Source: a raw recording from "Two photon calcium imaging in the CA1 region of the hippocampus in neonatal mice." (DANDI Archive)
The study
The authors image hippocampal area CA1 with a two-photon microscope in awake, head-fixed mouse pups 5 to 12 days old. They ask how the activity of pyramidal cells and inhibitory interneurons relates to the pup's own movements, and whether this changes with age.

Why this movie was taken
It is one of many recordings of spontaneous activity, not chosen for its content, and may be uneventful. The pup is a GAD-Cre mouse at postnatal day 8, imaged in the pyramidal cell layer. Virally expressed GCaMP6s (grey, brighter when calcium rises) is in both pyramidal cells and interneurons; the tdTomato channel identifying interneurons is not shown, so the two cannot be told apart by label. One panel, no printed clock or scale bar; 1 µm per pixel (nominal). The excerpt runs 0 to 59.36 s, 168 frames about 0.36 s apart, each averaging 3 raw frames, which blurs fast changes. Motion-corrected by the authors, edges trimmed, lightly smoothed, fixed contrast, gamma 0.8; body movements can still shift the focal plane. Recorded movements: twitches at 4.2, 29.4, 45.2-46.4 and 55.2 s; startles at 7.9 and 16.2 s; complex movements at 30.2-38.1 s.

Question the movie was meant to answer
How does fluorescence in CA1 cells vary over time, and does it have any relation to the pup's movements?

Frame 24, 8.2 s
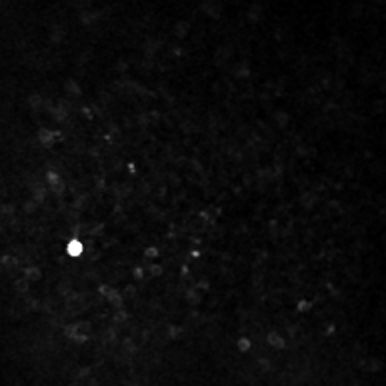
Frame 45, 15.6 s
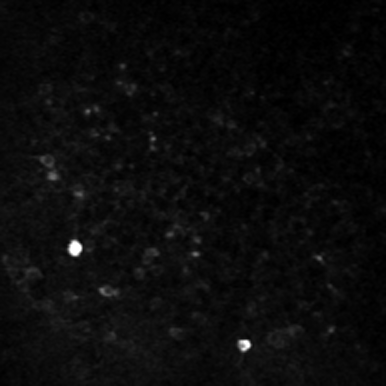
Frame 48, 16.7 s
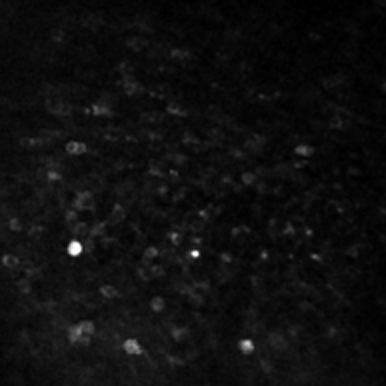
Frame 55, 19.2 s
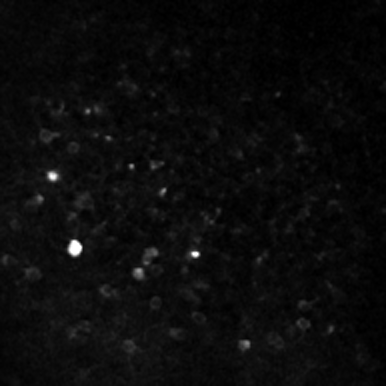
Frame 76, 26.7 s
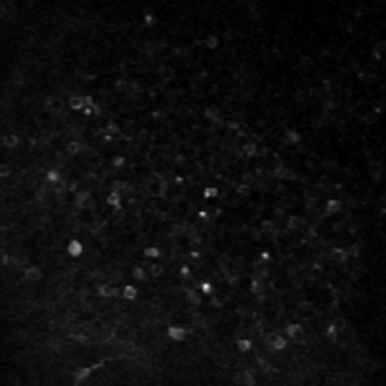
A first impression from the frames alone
One small cell brightens after every recorded twitch or startle and little otherwise. Seen: the cell is dim at 0.0 s, brightens after the 4.2 and 7.9 s events, then reaches or nears saturation after 16.2 s, by 30.9 s, and after the 45.2 and 55.2 s twitches. Per the notes, rises begin about 0.5-1.1 s after all six twitch or startle onsets, with no comparable rise elsewhere. The final burst outlasts that of most neighbours, which argues against a field-wide focus shift. Known: feedback from movement can reach CA1 in newborn rodents. Inference: this cell may receive unusually strong movement-related input, or be an interneuron that integrates the population. It was picked after the fact, and the 30.9 s rise could belong to either the twitch or the complex movement.

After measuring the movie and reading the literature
A movement-biased hippocampal cell, not strictly locked
In one minute of recording a small cell in a baby mouse's hippocampus brightened after all six recorded twitches and startles, but in a second minute what is very likely the same cell brightened after at most three of five twitches and also with no recorded movement, so it leans towards movement rather than following it strictly.

In a newborn rodent a twitch is also a sensory event, whose feedback can reach the hippocampus. The reader noticed one small bright cell that seemed to fire after every twitch or startle. Is it special?

The tests that limit the claim come first. In the pup's second recording the fields overlap, with a registration peak three times its nearest competitor and absent for other pups, and a compact cell lies within a pixel of the predicted place. There the rule loosens. A lenient onset test finds rises after 3 of 5 twitches (p=0.007), stricter thresholds 1 of 5 (p about 0.43), and the mean step is not above chance (p=0.16). The cell is silent at 43.5 s, falling at 49.2 s, and already rising before the 51.4 s onset. One of its largest rises, at 11.7 s, follows no recorded movement and shows no displacement. Across 249 matched positions, movement scores in one minute do not predict those in the other, though the matching is crude. The tdTomato channel and full-length trace could not be tested.

In the first movie the description is right: 6 of 6 events are followed by a rise, and all 6 detected rises follow a movement. The first response is small and disappears when population activity is removed. The jump near 30.9 s fits the complex movement at least as well as the twitch, on displaced frames. The cell ranks first of 262 regions, but some region equals it in 3.1% of shifts. It skips several movement-free population peaks, yet all six of its rises accompany population peaks, and movement and population predict it equally well (partial correlations 0.37 and 0.36).

Could processing make this? Averaging three frames blurs timing to 0.36 s and contrast clipping flattens the largest peaks; neither creates six rises in a stable spot with a flat surround and slow decay. Excerpting could mislead: this is about 504 of 12,500 raw frames, and the cell was picked after viewing it.

The best account is an ordinary P8 cell biased towards movement, partly sharing network activity and made to look perfect by selection. That it brightens is seen; sensory feedback and interneuron identity are untested.

The nearest paper is the source (PMC9363116): before P9 movement recruits pyramidal cells and interneurons, and movement-associated cells are counted per pup. What remains is one cell's incomplete reliability over two excerpts. Among the four other movies, the number of regions passing all chosen events exceeds chance in two; I claim nothing beyond those.

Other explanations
Functional rivals:
1. Dedicated movement-feedback cell, with extra rises due to unrecorded movements (about 12%). For: 6 of 6, and skipped population events. My motion proxy caught only 2 of 5 recorded twitches in the second movie (7.8, 49.2 s), so small movements could be missed. Against: no response at 43.5 s, falling signal at 49.2 s, rise from 50.8 s before the 51.4 s onset.
2. Coincidence plus selection (about 8%). For: 3.1% of shifts yield an equal cell; mean-step test in the second movie p=0.16. Against: 0 of 1500 random sets; lenient onset test p=0.007.
3. Focus or motion artefact (about 3%). Against: stable centroid, flat surround, slow decay. Only about 30.6-31.6 s is seriously affected.
4. Other, including a neighbouring structure contaminating the spot (about 5%).
Cross-cutting:
5. Interneuron (about 40%). For: compact, filled, bright; the paper finds interneurons recruited more often. Against: saturation fills any soma; no tdTomato. Untested.
6. Wrong cell match (about 10%). For: with the target masked, local patches either failed to find the place or nearly tied (0.252 against 0.248), and local offsets vary by several px. Against: global offset survives masking bright cells.

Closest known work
Nearest: PMC9363116 (opened), the source paper. Same: P5-8 CA1 cells active after movement, cells classed as movement-associated. Differs: population histograms and proportions. Left as new: only a one-cell description, over two one-minute excerpts, that locking seen in one is incomplete in the next.
PMC10217913 (opened): somatosensory stimulation evokes early sharp waves and CA1 firing in P5-6 rats in about 33% of trials, mean delay 188 ms. Same: sensory route and unreliable response. Differs: multiunit, anaesthetised rats.
PMC9762703 (opened): neonatal CA1 two-photon network development; its passages cite sharp waves following twitches and test sedation's effect on movement.
PMC7438055 (opened): cell-type and activity classifier; no movement-response result in passages read.
PMC11489827 (opened): chemogenetic silencing of neonatal CA1; none in passages read.
PMC11082381 (not opened, abstract only): entorhinal activity precedes early sharp waves.

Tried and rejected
Focus or drift: rejected. First circular-shift p of 0.014 included near-zero shifts; replaced by shifts over 2 s. First view that the second movie showed another field: overturned. Low-intensity margin flag at 11.7 s in the second movie: no displacement found. My earlier wording that the cell mostly fired at other times in the second movie was too strong: the lenient onset test gives 3 of 6 rises after a twitch. My earlier count of 3 of 4 supporting movies is narrowed to 2 of 4 by count. The neighbour at y 204, x 196 was kept separate.

